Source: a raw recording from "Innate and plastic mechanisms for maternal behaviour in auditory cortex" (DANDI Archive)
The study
Mouse pups away from the nest emit ultrasonic distress calls, and virgin females can learn to retrieve them while co-housed with a mother and litter. The authors imaged calcium in excitatory or inhibitory neurons of the auditory cortex of female mice while playing pure tones, recorded pup calls, and calls morphed to be faster or slower. They ask how much of the cortex's sensitivity to pup calls is innate and how experience and oxytocin shape it.

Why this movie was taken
It is one of many recordings made at stages of co-housing, with retrieval tested every 12 h. This C57BL/6 virgin, still classed as naive, was imaged 24 h before her first retrieval. Pup calls morphed in tempo (changed interval between syllables) were played; sound times are not stored. The session label includes "61f", listed among the prototypical calls. In vivo two-photon imaging of a calcium indicator (type not recorded) in excitatory neurons; a cell brightens as calcium rises with firing. One grey panel, fixed contrast, 232 frames at about 3.9 per s (0-59.14 s), excerpted from a 2020-frame recording. Running mean of 3 frames (0.8 s), slight smoothing, no motion or bleaching correction; brief events are blurred. Scale not recorded; the picture may be rotated or mirrored.

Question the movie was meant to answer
Which excitatory neurons, if any, change in brightness during playback of tempo-morphed pup calls at this stage, when, and how strongly?

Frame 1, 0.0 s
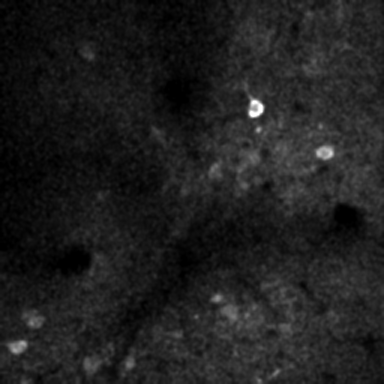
Excitatory neurons of the auditory cortex, probably in the upper layers, sit here in a mesh of dendrites and axons fed by blood vessels. Sound reaches them through thalamic and local cortical synapses, and inhibitory cells, not imaged here, limit their firing. Each spike opens voltage-gated calcium channels, and the indicator reports the summed calcium, which typically rises quickly and decays over a second or so. The experiment probes whether, in a virgin a day before her first retrieval, any of these cells respond to pup calls whose syllable interval has been altered. In other co-housed virgins, single-unit responses to pup calls in auditory cortex grew up to the onset of retrieval (PMC8387235).

At the start, the visible population looks sparse. One neuron far outshines the rest, with a ring of signal around a dimmer nucleus, as expected for a cytosolic indicator, and a thin process, probably a dendrite, leaving its soma. A neighbour and a cell at the tissue's far edge are moderately bright, while a few others barely exceed the neuropil, the diffuse haze of fine processes. The dark round gaps and the oblique dark band are probably vessels or their shadows. A single frame cannot separate recent firing from strong indicator expression, so the brightest cell may simply be heavily labelled; only changes over time will tell.

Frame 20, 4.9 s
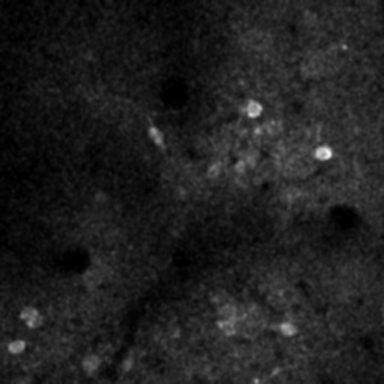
Individual excitatory neurons are firing in separate, staggered episodes rather than as one synchronized population. A neuron below the oblique dark band, almost lost in the neuropil at 0.8 s, lights up by 1.5 s, saturates the display by 2.6 s and has faded strongly by 4.9 s. This probably reflects a spike burst that opened calcium channels faster than pumps and buffers could clear the calcium; the display ceiling hides its true peak.

The initially brightest neuron stays high until 1.5 s and then dims, so its brightness was at least partly recent activity, not just heavy labelling. Its neighbour brightens modestly and stays raised. By 4.9 s an elongated soma beside the upper vessel gap, with thin processes, has emerged. Slight tissue or focus shifts could alter small changes, but hardly cells moving in opposite directions.

Without sound times, tempo-driven responses cannot be told from spontaneous firing.

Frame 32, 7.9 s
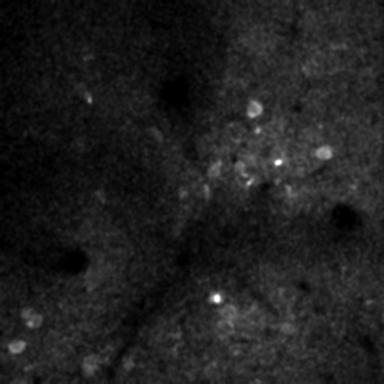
Calcium is being cleared from the neurons active earlier, though the brightest upper neuron first fires again briefly, and then a second set of much smaller structures becomes active almost together. The elongated soma beside the upper vessel gap and the lower neuron that flared earlier lose more than half their peak excess by about 6.9 s and near neuropil level by 7.7 s. The brightest upper neuron rebounds between 5.1 and 5.9 s before resuming its decline, so its slow dimming includes renewed spiking; its neighbour falls to about half by 7.9 s. A small body at the upper edge of the tissue also flares near 5.4 s and decays within about a second.

By 7.4 s, several spots and short curved segments light up on both sides of the dark band, and a small process beyond the upper vessel gap joins by 7.9 s. Most look narrower than somata, so they are probably dendrites crossing the imaging plane, filled with calcium by back-propagating spikes or local dendritic spikes in cells whose bodies lie elsewhere. Their close timing qualifies the earlier picture of purely staggered activity and could reflect shared input, perhaps a call, or branches of the same cell. The tissue stays aligned and neighbouring somata keep their outlines, so a focus shift is unlikely to explain it.

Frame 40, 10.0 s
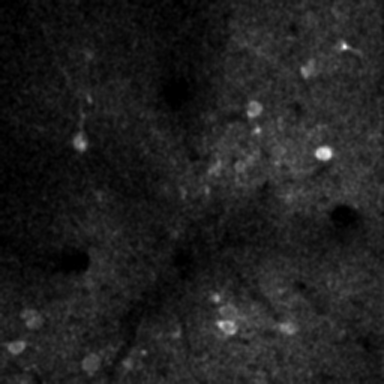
The calcium transients in the dendrite-like spots are decaying, and firing shifts to several cell bodies. The compact spots on both sides of the dark band fade strongly by about 9.0 s. Meanwhile a soma in the upper tissue begins to rise at 8.2 s, peaks near 8.7 s and declines, as expected for a brief spike burst. Of the two bright upper neurons, the neighbour of the initially brightest cell climbs from about 8.4 s, nearly doubles its excess signal by 9.7 s and stays high at 10.0 s, suggesting continued spiking, while the initially brightest cell dims.

Between 9.2 and 9.7 s, widely separated cells switch on together: a soma with a thin process on the far side of the upper vessel gap, a ring-shaped soma below the band, weakly the lower neuron that had burst near 2 s, and a fine process at the upper edge, where a body had already flared near 5.4 s. Separate cells recruited this closely probably share input, perhaps a call, though spontaneous network activity is equally possible. The 0.8 s averaging hides their exact order. The small process seen at 7.9 s lines up with the first soma's process, but it peaked near 8.4 s, while that soma was still silent. If it is that cell's dendrite, its event stayed local; it may equally belong to another cell.

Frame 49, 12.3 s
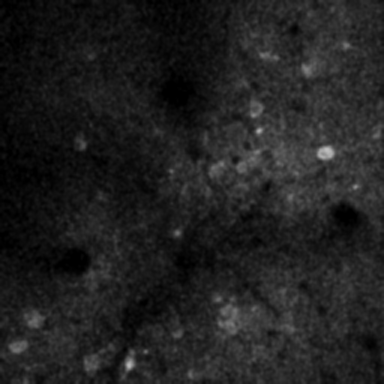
Calcium clears from the jointly recruited cells at different rates, then one other neuron fires largely on its own. The ring-shaped soma below the band loses most of its excess signal by about 10.8 s, whereas the soma beyond the upper vessel gap fades steadily to a faint remnant by 12.3 s. The fine upper process stays bright until about 11.5 s before dropping. A shared onset therefore did not give a shared time course; differences in spike number, later firing or calcium handling could explain this.

The brightest neuron declines slowly, and its cytosolic rim reappears around the nucleus, suggesting weakening activity over a high baseline.

Beside the lower end of the dark band, a previously dim soma with a short process flares by 11.3 s, stays high through 11.8 s and is dimming by 12.3 s, probably after a spike burst. Its lone onset could be spontaneous or a selective sound response. Faint segments appearing elsewhere at 12.3 s coincide with a slight tissue shift, so they are weak evidence of firing.

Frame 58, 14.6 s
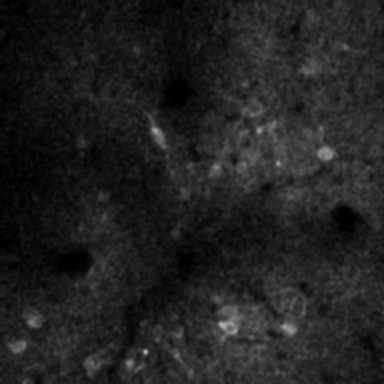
The cortex passes through about a second of low activity, then a new group of neurons becomes active. Until 13.3 s no new soma clearly rises. The soma beside the lower end of the dark band dims only gradually, while a small spot higher along the band, probably a dendrite, peaks near 12.6 s and fades by 13.3 s.

At 13.8 s a compact spot among the upper neurons lights up, then decays. It sits where one of the dendrite-like spots flared near 7.7 s, together with the same short curved segment, so the two are probably branches driven together again. By 14.3 s the elongated soma beside the upper vessel gap returns with its thin processes, and by 14.6 s the ring-shaped soma below the band and the lower neuron beside it, the same pair as near 9.5 s, brighten strongly. Repeated joint recruitment would fit shared input, perhaps a call.

A thin-rimmed outline of another cell also appears near 14.3-14.6 s and several somata change shape, so the tissue is probably beginning to shift. This makes small changes here less certain. The strong rises of the paired neurons are too large for that.

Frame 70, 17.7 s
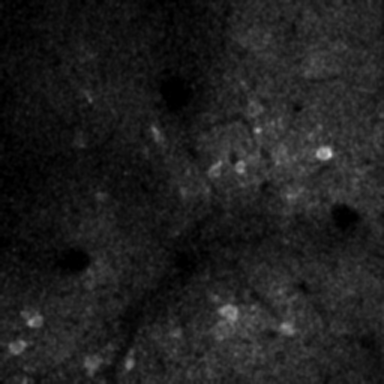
The jointly recruited neurons below the band pass their calcium peaks at slightly different times, and activity then moves to an adjacent cell. The ring-shaped soma peaks near 15.4 s, while the lower neuron farther along the same side peaks near 15.6 s and holds its signal longer. Both decay over the next 1-2 s, the ring-shaped cell merging into neuropil by about 17.2 s. The second cell probably fired longer. The tissue slips sideways most near 15.6 s, but by less than a tenth of a soma width, and both cells are already far above their starting level by 14.8 s, so calcium, not movement, drove their rises.

By 16.6 s, the soma touching the ring-shaped cell, previously a dim patch, shows a bright cytosolic rim, and it is fading by 17.7 s. The tissue has realigned by then, so this is probably firing that follows its neighbour's rather than refocusing.

The elongated soma beside the upper vessel gap loses about half its signal by 16.1 s, a decay of 1-2 s like that of firing cells, while two small upper structures brighten modestly by 17.2 s. None of these onsets can be assigned to a call.

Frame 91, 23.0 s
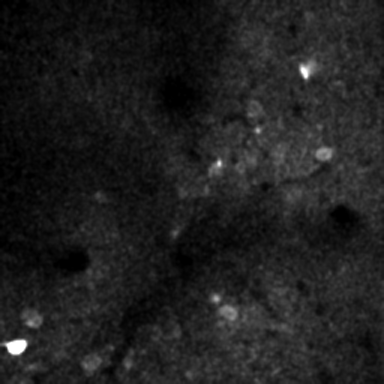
Firing stays weak for about two seconds, then neighbouring and later distant excitatory neurons fire in strong bursts. From 18.4 to 19.5 s mainly two small structures brighten, a spot on the dark band and a tip beside an upper soma, probably dendrites. By 20.5 s the soma whose rim was fading at 17.7 s and a compact body next to it light up together, and calcium signal fills a thin process leaving the soma, probably a dendrite invaded by spikes. The soma drops substantially by 21.2 s, while the compact body decays over about 2 s, perhaps after more spikes.

Between 22.0 and 23.0 s, a previously steady soma across the band saturates, showing a short process, while a wedge-shaped structure in the upper tissue flares. The upper tip also returns, and the band spot does so faintly. This near-synchrony suggests shared input, perhaps a call, though spontaneous activity remains possible. The steady neighbours make a focus shift an unlikely cause of these large rises.

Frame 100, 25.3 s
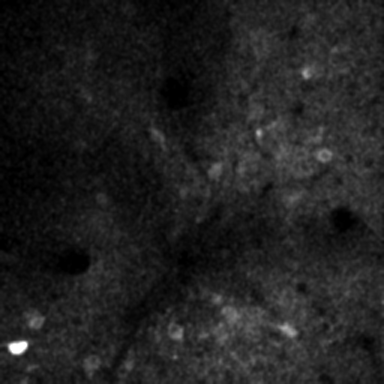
Calcium is clearing from most of the recently active cells, and then a new group becomes active. The wedge-shaped structure in the upper tissue fades steadily over about 2 s, and the soma and compact body below the band dim gradually, consistent with firing that has slowed while pumps extrude calcium. The neuron across the band stays saturated throughout, so it either keeps spiking or is decaying from a peak hidden by the display ceiling.

At 25.1 s the elongated soma beside the upper vessel gap reappears. By 25.3 s a ring-shaped soma and a more distant elongated cell with a thin process brighten below the band, along with the surrounding neuropil, perhaps as many fine processes become active together.

This resembles the sequence near 14.3-14.6 s and could be shared input, perhaps a call. But the bright upper neuron again changes from filled to a thin rim and the tissue shifts slightly, so movement may explain part of it, especially the elongated soma. The distant cell's sharp rise is stronger evidence of firing.

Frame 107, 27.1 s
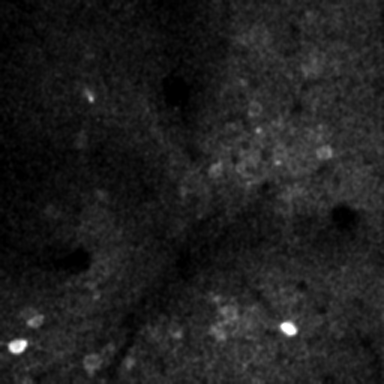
The elongated neuron below the band fires a strong, outlasting burst while its neighbours fall quiet. Its soma saturates between 25.3 and 25.9 s and stays at the display ceiling to 27.1 s, its bright area shrinking slightly after about 26.6 s as the calcium probably starts to be cleared. Around 25.9-26.1 s a thin process and a small spot beside it light up, then fade well before the soma. They are probably a dendrite invaded by spikes, since small compartments generally lose calcium faster. The tissue slips by a fraction of a cell near 25.6 s, but this large rise outlasts that slip, so firing drove the cell's onset at 25.3 s. The cell occupies the place of the lower neuron that burst near 2 and 15.6 s, so this is the same neuron firing again.

The nearby ring-shaped soma and the neuropil around it dim by about 26.6 s, so any shared input was brief or recruited them weakly. A short segment on the band brightens near 25.9 s and decays within a second, and a narrow structure beyond the upper vessel gap flares at 26.9-27.1 s; both are probably dendrites. The neuron across the band eases off the ceiling from about 25.6 s and stays slightly below it, so its spiking has probably slackened.

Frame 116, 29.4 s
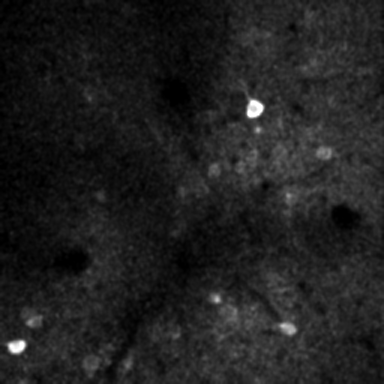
The upper neuron that was brightest at the start fires a second strong burst, apparently with little recruitment of its neighbours. Since about 13 s it had been only a faint cytosolic ring, so much of its early brightness was firing and not heavy labelling. From that ring at 28.7 s it saturates the display by 29.2 s, and a thin process, probably a dendrite invaded by spikes, becomes visible in the same place as at the start. By 29.4 s its darker nuclear centre is smaller and brighter, so calcium is still high. Nearby somata and the small spot beside it hardly change and the tissue stays aligned, which argues against a focus shift. The burst could be spontaneous or a selective response to a call.

The elongated neuron below the band stays near the display ceiling until about 28.2 s, then dims as calcium is cleared. A compact spot on the same side peaks near 28.7 s and decays, while a thin process at the tissue edge is active only around 27.9-28.2 s.

The neuron across the band regains full saturation by about 28.0 s, probably through renewed spiking, and begins to ease again by 29.4 s.

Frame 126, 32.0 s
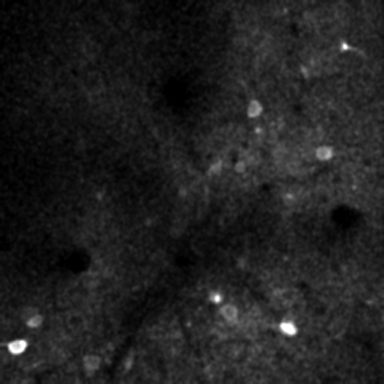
The upper neuron's burst ends and its calcium is cleared, while the elongated neuron below the band and the neuron across the band fire again. The upper soma loses its saturation soon after 30.0 s and fades to a moderate level by 32.0 s, a smooth decay with no sign of renewed strong firing.

The elongated neuron, still dim at 30.0 s, saturates by 30.7 s and stays near the ceiling. This is its fourth clear burst, after those near 2, 15.6 and 26 s. The uneven gaps of about 5 to 13 s do not point to one simple repeated call, and spontaneous firing is equally possible.

The neuron across the band loses about two fifths of its displayed signal by 31.0 s, decaying over some 2 s, then jumps back toward saturation at 32.0 s. Its long bright state is therefore refreshed by new bursts and is not one fixed plateau.

A small body with a thin, curved process in the far upper tissue, where a process was active near 5 and 10 s, rises from 30.7 s and is bright by 31.2 s. By 32.0 s the process has dimmed more than the body. It is probably a dendrite, or a soma clipped by the imaging plane. The compact spot below the band, which had faded, flares again by 32.0 s. These staggered onsets among steady neighbours point to separate firing episodes and not a focus shift.

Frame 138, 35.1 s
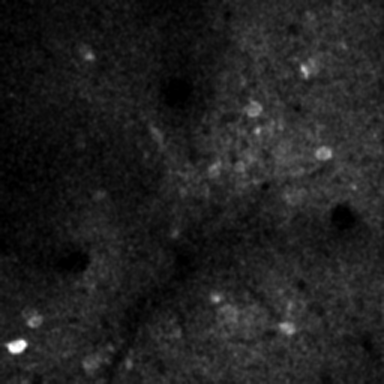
The two cells active below the band clear their calcium, then a modest new episode begins, perhaps with a brief slight refocusing. The elongated neuron leaves saturation between 32.5 and 33.0 s and is dim by 34.1 s, before a small rise at 34.6 s. The compact spot peaks near 32.5 s and decays more slowly, over about 2.5 s, perhaps from extra spikes. The far upper body loses more than half its signal by 33.0 s, whereas the neuron across the band stays saturated.

From 34.1 to 34.6 s, a soma far beyond the upper vessel gap brightens, and by 35.1 s the wedge-shaped structure in the upper tissue flares, both probably firing. A ring-shaped cell near the elongated neuron shows only around 34.6 s, for under a second, as the upper neuron that burst at 29 s becomes a lopsided rim. That is shorter than the somatic calcium decays seen here, so a momentary depth shift may have exposed it, although the field as a whole stays aligned.

The elongated soma beside the upper vessel gap also returns faintly, after appearances near 4.9, 14.3 and 25.1 s. The tissue was steady at 4.9 s and is not visibly displaced now, and the first two appearances decayed over a second or two like calcium signals, so firing is the likelier cause, at least for those. The roughly 10 s spacing could reflect regular playback, but this cannot be confirmed without sound times.

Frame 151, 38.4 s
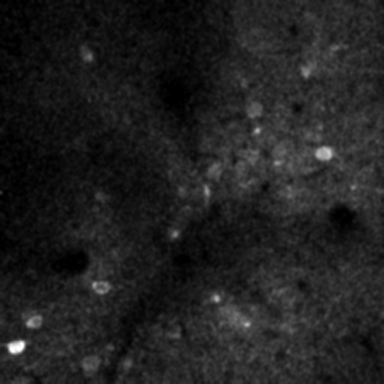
The neurons active at 35 s clear their calcium, single cells fire in turn, and a looser group then becomes active. The wedge-shaped structure peaks near 35.6 s and decays over about 3 s, and the elongated neuron below the band sinks almost to neuropil level by 36.9 s. The soma far beyond the upper vessel gap, faint at 36.1 s, flares by 36.9 s and then declines, a second, stronger burst after its modest rise at 34.6 s.

By 37.9 s, a narrow segment near the upper end of the band and a compact spot below the band light up, and a short upper process flickers on; these are probably dendrites. At 38.4 s a previously invisible soma near the lower vessel gap shows a bright cytosolic rim around a dark nucleus. Its neighbours keep their outlines, so it has probably just begun firing. The spread of onsets over half a second or more suggests loose shared input or independent firing.

The brightest upper neuron fills in again from 37.4 s, through renewed spiking, refocusing or both.

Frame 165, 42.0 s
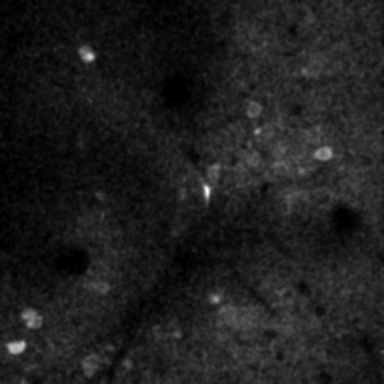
Most excitatory cells are clearing calcium, while small processes and then a few cells fire in brief turns. The rimmed soma near the lower vessel gap fades sharply by 39.7 s, so its episode was short. At that time a compact spot and a curved segment among the upper neurons peak together, then fade within about a second. They are the same pair that lit together near 7.7 and 14 s, and the compact spot has now peaked six times about 6-7 s apart. They are probably branches of one cell, perhaps driven at a regular interval.

By 40.7 s the rimmed soma returns almost as strongly as before, and a second body brightens against a neuron near the long-saturated cell across the band. The tissue does not visibly shift, and that body stays raised to 42.0 s, so both are probably firing, recruited within a fraction of a second of each other. The long-saturated cell itself dips near 39.4 s and rebounds by 40.2 s.

The narrow segment at the upper end of the band, nearly lost by 40.7 s, flares by 41.5 s and saturates by 42.0 s, as the soma far beyond the upper vessel gap brightens strongly, its third episode since 34.6 s. Their overlapping rises could reflect shared input, perhaps a call, or coincidence. The long-saturated neuron then dims steadily, suggesting slower firing.

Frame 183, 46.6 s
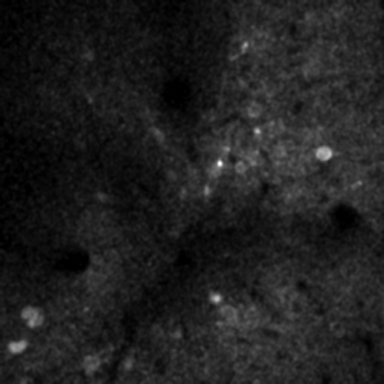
The neurons active at 42 s clear their calcium while a cell near the long-saturated neuron fires strongly, and then small structures fire in turn. The body that appeared beside its neighbour at 40.7 s nearly doubles its signal by 43.0 s, clearly brighter than the cell it touches, and decays over the next 3-4 s. Its partner keeps its level, so this is firing in one cell of the touching pair and not refocusing of both.

The soma far beyond the upper vessel gap drops to a faint remnant by 44.3 s, and the narrow segment at the upper end of the band dims strongly by 43.5 s but stays weakly visible. A spot on the band appears briefly at 44.3 s. At 45.1 s the compact spot below the band peaks and the compact spot among the upper neurons lights up again, about 6 s after its last peak, and fades within about a second, as expected of a dendrite.

By 45.8 s the elongated soma beside the upper vessel gap returns faintly with its process, its fifth appearance at roughly 10 s spacing. A regularly repeated input could explain this, but a different rhythm in the compact spot shows that no single cadence governs all the cells. A spot beside an upper soma rises with it and is brighter at 46.6 s, when a curved process at the upper edge joins; this localized growth favours firing, perhaps from shared input. The long-saturated neuron keeps dimming.

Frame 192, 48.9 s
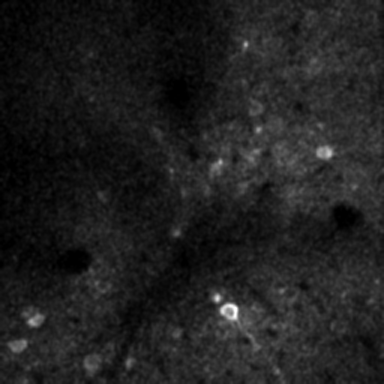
A ring-shaped neuron below the dark band starts a strong burst after a second of general decline. Its soma is barely above neuropil until 48.1 s, shows a clear cytosolic rim at 48.6 s and reaches the display ceiling by 48.9 s. The nucleus remains darker, and a long thin process, probably a dendrite invaded by spikes, lights up away from the soma. The tissue slips sideways near 47.6-48.1 s, by under a tenth of a soma width, and has largely returned by 48.9 s. It cannot explain a rise this large in one cell while its neighbours stay nearly unchanged.

The compact spot beside it, which had decayed by about 47.6 s, rebounds with it. The two occupy the same places as the pair that fired together at 20.5 s, so they may share input or be parts of connected cells, although the spot has also fired without the soma. A call or spontaneous activity could drive them.

Earlier, the curved upper process peaks near 47.1 s and the spot beside the upper soma fades by 47.6 s, as calcium leaves these small compartments. A spot on the band, probably a dendrite, rises at 48.1 s, peaks near 48.6 s and is already weakening.

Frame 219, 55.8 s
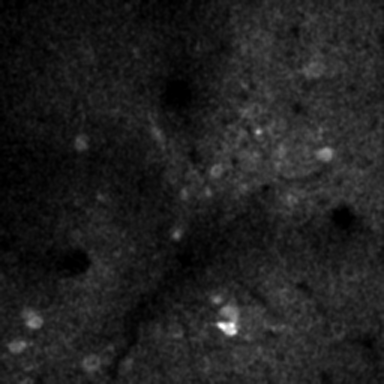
Two touching neurons below the dark band take turns firing. The ring-shaped soma stays near the display ceiling to about 50.9 s, its nucleus now filled, then dims to 52.2 s, rises again by 53.5 s and fades by 54.8 s, so it probably fired a second burst. Its neighbour, the cell that fired at 9.7 and 15 s, shows a moderate episode at 51.2 s, fades, then saturates at 55.8 s while the ring-shaped cell stays dim. These opposite changes argue for separate firing. The compact spot decays without following the second burst, weakening the suggested link between it and the ring-shaped cell.

The band spot, probably a dendrite, rises by 51.2 s and declines after about 52.7 s; a soma on the upper side of the band flares at 52.2 s and is nearly gone by 54.8 s. The brightest upper neuron climbs smoothly from 50.2 to 52.7 s and decays to 55 s, probably a bout of sustained spiking.

At 55.8 s the elongated soma beside the upper vessel gap returns, its sixth appearance at roughly 10 s spacing, together with the soma on the far side of that gap that had fired near 10 s, alongside the same neighbour below the band. Repeated joint recruitment again fits shared input, perhaps a call. The tissue shifts slightly at this moment, so movement may contribute to the elongated soma's faint return, though not to the neighbour's saturation.

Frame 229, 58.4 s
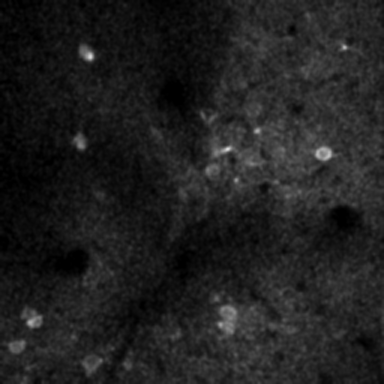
The burst in the neuron below the band ends while firing moves to two cells beyond the upper vessel gap. The saturated neuron holds near the display ceiling until 56.6 s, then fades steadily to about the level of its touching ring-shaped neighbour by 58.4 s, as pumps probably clear its calcium. The soma on the far side of the gap, faint at 55.8 s, brightens by 56.3 s with a thin process, rises again to a second peak near 57.6 s and dims by 58.4 s, so it probably fired at least two bursts. A second, more distant soma, nearly invisible at 56.6 s, appears at 57.1 s and is strongly bright from 57.6 s. This is the cell that fired near 34.6, 36.9 and 42 s. The staggered onsets suggest separate firing or loosely shared input, perhaps a call.

At 58.4 s a short segment, small spots and a forked process light up together in the upper tissue, probably dendrites. A bright upper neuron and the ring-shaped cell simultaneously show sharper rims, so a depth shift may have exposed some of them. The elongated soma beside the gap has nearly gone.

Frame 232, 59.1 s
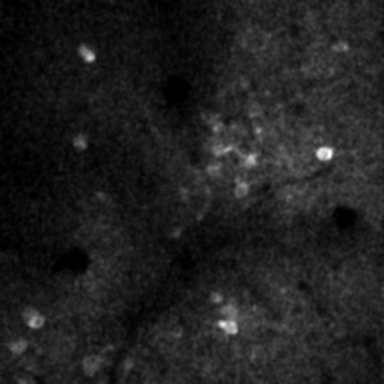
Several upper neurons and one lower cell brighten within the last 0.7 s, probably through firing mixed with a slight depth shift. The bright upper neuron fills in from its ring as its signal nearly doubles from its 58.1 s level, too large a rise for refocusing alone. The forked process fades, while a small spot gives way beside it to the thin-rimmed soma that flared near 52 s, a change that suits a small change of focus. The tissue stays aligned sideways, so the drift, if present, is slight.

The bright segment now joins a brightening soma through a thin process, so it is probably that cell's dendrite. The soma more than doubles its signal from 58.4 s as the segment passes its peak and dims, which fits a spike burst, with refocusing a possible contributor.

Beyond the upper vessel gap, the first soma keeps clearing calcium while the second stays bright. Below the band, one touching neuron brightens abruptly at 59.1 s as its partner dims, probably through new firing.

The recording shows sparse, mostly staggered bursts, but without sound times none can be assigned to tempo-morphed calls.

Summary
Excitatory neurons of the auditory cortex admit calcium when they spike, and pumps then clear it. Here sparse, mostly staggered bursts ride on a steady neuropil haze, in keeping with recordings in awake rats where sounds drive high firing in fewer than 5% of neurons at any instant (PMC2214813). The initially brightest upper neuron fades to a thin ring by about 13 s and saturates again at 29.2-30.0 s, so much of its early brightness was firing, not heavy labelling. The elongated neuron below the band bursts four times, peaking near 2.3, 15.6, 26.4 and 31.2 s. A neuron across the band saturates from 22.5 s, is refreshed near 27.6, 32.0 and 40 s, and fades after 41 s. Small groups rise nearly together at 9.2-9.7, 14.3-14.6 and 55.6-55.8 s, then decay at different rates. The soma on the far side of the upper vessel gap fires near 10 and 56-58 s; a different, more distant soma fires near 34.8, 36.9, 42 and 57-59 s. Two touching neurons below the band fire at mostly different times. Thin processes, probably dendrites, often clear calcium before somata.

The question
Partly. The movie shows which excitatory neurons change and when, but not whether tempo-morphed calls caused it, because sound times are missing. Clear changes occur in the brightest upper neuron (0.0, 14.6 and 29.4 s), the elongated neuron below the band (29.4 versus 42.0 s), the neuron across the band (14.6 versus 29.4 s), the distant soma beyond the upper gap (42.0 s) and the two touching somata below the band, one at 14.6 and 55.8 s, the other at 48.9 s. Several go from near neuropil to the display ceiling, so true amplitudes are hidden. Onsets pooled across about thirty cells and processes show no common period, so no playback cadence can be read from the population. The tissue slips by up to about a tenth of a soma near 12.5, 15.6, 25.6, 47.7 and 55.8 s, which weakens small changes there but not the large bursts. Tempo preference and innate sensitivity cannot be judged.

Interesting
1. The elongated soma beside the upper vessel gap reappears six times, 9.9-10.5 s apart, while a compact dendrite-like spot among the upper neurons peaks about every 6.3 s from 7.7 to 45.1 s, with a weaker rise near 52 s. Such regularity could reflect regular playback driving particular cells, or intrinsic rhythms. Movement explains it poorly: two different periods coexist, and the soma's first, large appearance came in steady tissue, though later ones are faint and two coincide with slips. I picked these two out of many structures, and the soma showed no such strict rhythm in another recording of the same field, so I am confident of the recurrence here, not its cause. Sound timestamps, a calcium-insensitive second fluorophore and silent trials would separate these.

2. The neuron across the band is bright for about 19 s, but not on one plateau: it dips near 26.5 s, loses about two fifths of its displayed signal by 31.0 s and dips again near 39.4 s, each time rebounding. Repeated bursts adding calcium faster than it is cleared fit best; very slow clearance or poor cell health fit less well, since it decays over seconds between rebounds and returns to its early level by the end. Targeted patch recording and repeat imaging across days would test it.

3. Touching neurons below the band take turns from 49 to 59 s. Local inhibition or merely independent inputs could produce this; I have low confidence in any interaction, as only a few alternations occur. Cross-correlation over the full recording and single-cell optogenetic stimulation would test it.

